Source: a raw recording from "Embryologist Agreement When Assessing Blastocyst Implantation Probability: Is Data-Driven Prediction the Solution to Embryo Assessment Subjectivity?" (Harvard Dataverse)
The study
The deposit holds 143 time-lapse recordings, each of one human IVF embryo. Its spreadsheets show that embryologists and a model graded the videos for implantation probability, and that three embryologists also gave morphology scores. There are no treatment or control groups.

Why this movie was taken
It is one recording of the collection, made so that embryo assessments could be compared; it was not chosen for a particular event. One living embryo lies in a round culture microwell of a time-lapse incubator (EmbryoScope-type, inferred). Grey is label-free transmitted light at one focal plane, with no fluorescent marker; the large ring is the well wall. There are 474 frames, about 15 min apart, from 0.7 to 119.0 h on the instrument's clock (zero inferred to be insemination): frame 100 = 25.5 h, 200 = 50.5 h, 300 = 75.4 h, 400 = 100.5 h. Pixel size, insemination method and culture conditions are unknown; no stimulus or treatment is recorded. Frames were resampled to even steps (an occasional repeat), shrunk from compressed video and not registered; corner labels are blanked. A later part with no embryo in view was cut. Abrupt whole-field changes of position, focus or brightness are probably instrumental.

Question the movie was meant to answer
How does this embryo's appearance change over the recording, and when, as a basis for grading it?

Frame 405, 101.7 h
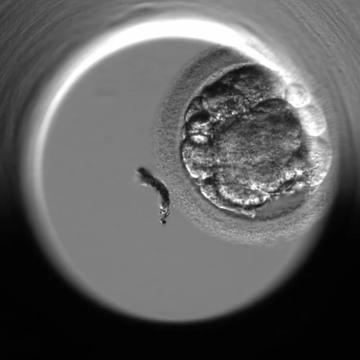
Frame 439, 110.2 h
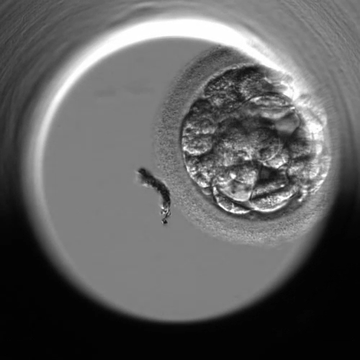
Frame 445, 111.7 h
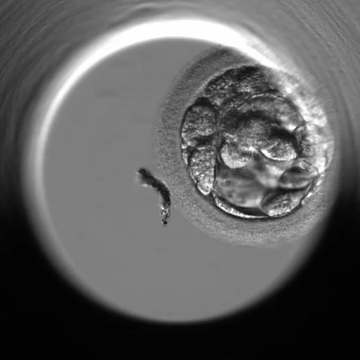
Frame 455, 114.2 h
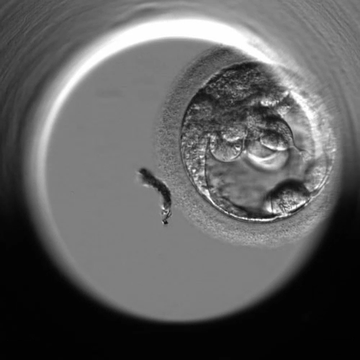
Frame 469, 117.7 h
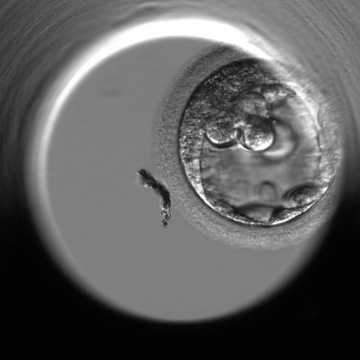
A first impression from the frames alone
The blastocyst forms inside the previously demarcated core, like a smaller blastocyst nested within a shell of excluded cells. Seen: at 101.7-102 h a smooth, nearly straight border separates a round core from the upper-left cells. The core becomes lobed by 105.2 h, then clear spaces open within it from about 107 h. At 111.7 h a thin arc still bounds the cavity, with excluded cells outside it. Inference: the 102 h border may already mark which cells will seal an epithelium, about 5 h before any cavity shows. Partial compaction is known; a visible early border that predicts the later blastocoel wall would be a more specific and testable feature for grading.

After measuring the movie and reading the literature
Blastocyst forms inside core; border's forecast unproven
In this one human embryo the fluid cavity opens inside the compacted central mass and leaves a crescent of left-out cells against the shell, as is known for partly compacted embryos, but the sharp border seen at 102 hours becomes unreadable before the cavity opens, and tracking cannot decide whether it is the same border as the later cavity wall.

The main test first: tracking does not settle whether the 102 h border becomes the cavity wall, and the tests that would settle it (cell identity in depth, junction markers, many embryos) cannot be run on this movie.

In some human embryos not every cell joins the compacting mass; the blastocyst forms from the compacted part and the rest is left beneath the zona. This embryo shows that, 1 of 1. From about 81 h a smooth core stands apart from a few peripheral cells. At 100.5-103.5 h the core is round with a sharp upper-left border. Gaps open inside from about 107 h, and by 111-112 h a cavity has a thin wall with granular cells outside. Those cells later form a thick crescent.

The first reader proposed that the 102 h border already marks the cells that will seal the cavity. Between 103.7 and 106 h the core is lobed, the upper border fades on the forward track, and two cell outlines surface that end inside the wall. Forward tracks from 102 h reach the wall at 1 of 4 smoothing settings, and closure fails at 3 of 4, while the outer-edge control closes to 0.5 px at all four in that sector. A plain circle overlaps the wall at least as well as the 102 h border. Yet backward tracks from the wall reach the 102 h border within 1 px at 3 of 4 settings, and walls shifted by 10 px do not. The left sector is uninformative because the control fails there at weak smoothing.

One focal plane means that two optical depths could pass for one moving edge, and codec refresh 16 frames apart could displace edges. Neither could make the cavity.

Of three other embryos, one clearly cavitates beside excluded cells (CGBE_1021), one is ambiguous (VJEC_1339) and one does not (VMIP_960). None was tracked quantitatively. In CGBE_1021 one bulging cell becomes flush with the mass before cavitation, so an outline some hours early need not be final.

I favour partial compaction with a lobed phase and regained outline before cavitation; that this is loss and return of adhesion is inferred. The nearest paper opened, PMC9883889, reports decompaction and recompaction in 59.8% of 281 morulae, and PMC13059644 describes excluded cells pressed on the zona. The nested form is therefore known; only the border's forecast would be new, and it is unproven. The source paper was unavailable; its record does not mention the event.

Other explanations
1. The 102 h border is the future cavity wall, unbroken (about 20%). For: the selective backward tracks. Against: forward tracks land on the wall at 1 of 4 settings, closure fails at 3 of 4, the edge fades at 417-423, and a circle overlaps the wall as well. Even if true, one embryo would not show prediction.
2. Rotation or projection: different optical depths show at 102 and 112 h (about 10%). For: one focal plane and overlapping transparent cells. Against: zona and debris move 2 px or less, which excludes stage movement, not rotation inside the zona.
3. Excluded cells recruited across the border at 104-107 h (about 5%). For: a cell appears at the boundary and ends inside. Against: it may be a core cell made visible as the core became lobed.
4. Codec refresh at 417 and 433: cannot create the cavity, but could delay or sharpen border changes and so upset the tracking.

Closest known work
Nearest: PMC9883889 (opened): 349 human time-lapse embryos, 281 morulae; defines excluded and extruded cells, with extruded cells not included in the blastocyst; 59.8% of morulae decompact and recompact. Same: cells left out, blastocyst from the compacted part. Differs: the passages read do not trace a border to the cavity wall.
PMC13059644 (opened): says excluded blastomeres may be compressed against the zona, giving a smoother trophectoderm look; matches the late crescent.
PMC10772106 (opened): 835 blastocysts, 24% excluded, 14% extruded or both; ploidy, no border tracing in the passages read.
PMC13124717 (opened): partial compaction and live birth in 3,103 transfers; no wall geometry in the passages read.
PMC5575028 (opened): excluded cells loosely attached outside blastocysts, with chromosome loss; genetic rather than geometric.
Left as new: only the question whether an early border becomes the wall, which this movie does not settle.

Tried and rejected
My first reading, that tracking counts against the border being the wall, was withdrawn: the test was one-directional. Running it both ways with shifted seeds at four smoothings gave a split result. Also withdrawn: that the left border persists, since the outer-edge control fails there at weak smoothing and shifted seeds do as well. Polar kymographs: ambiguous and crossed by refresh steps. Optical-flow advection: round trip 2.0 px, endpoint 4.6 px median and 21.5 px maximum from the wall; not discriminating. Central texture: detects cavitation, does not separate the lobed phase. Missing and not runnable here: cell-identity tracking in depth, junction or actin markers, and scoring across the 143 videos. Searches for a paper tracing an early border to the wall: none found.

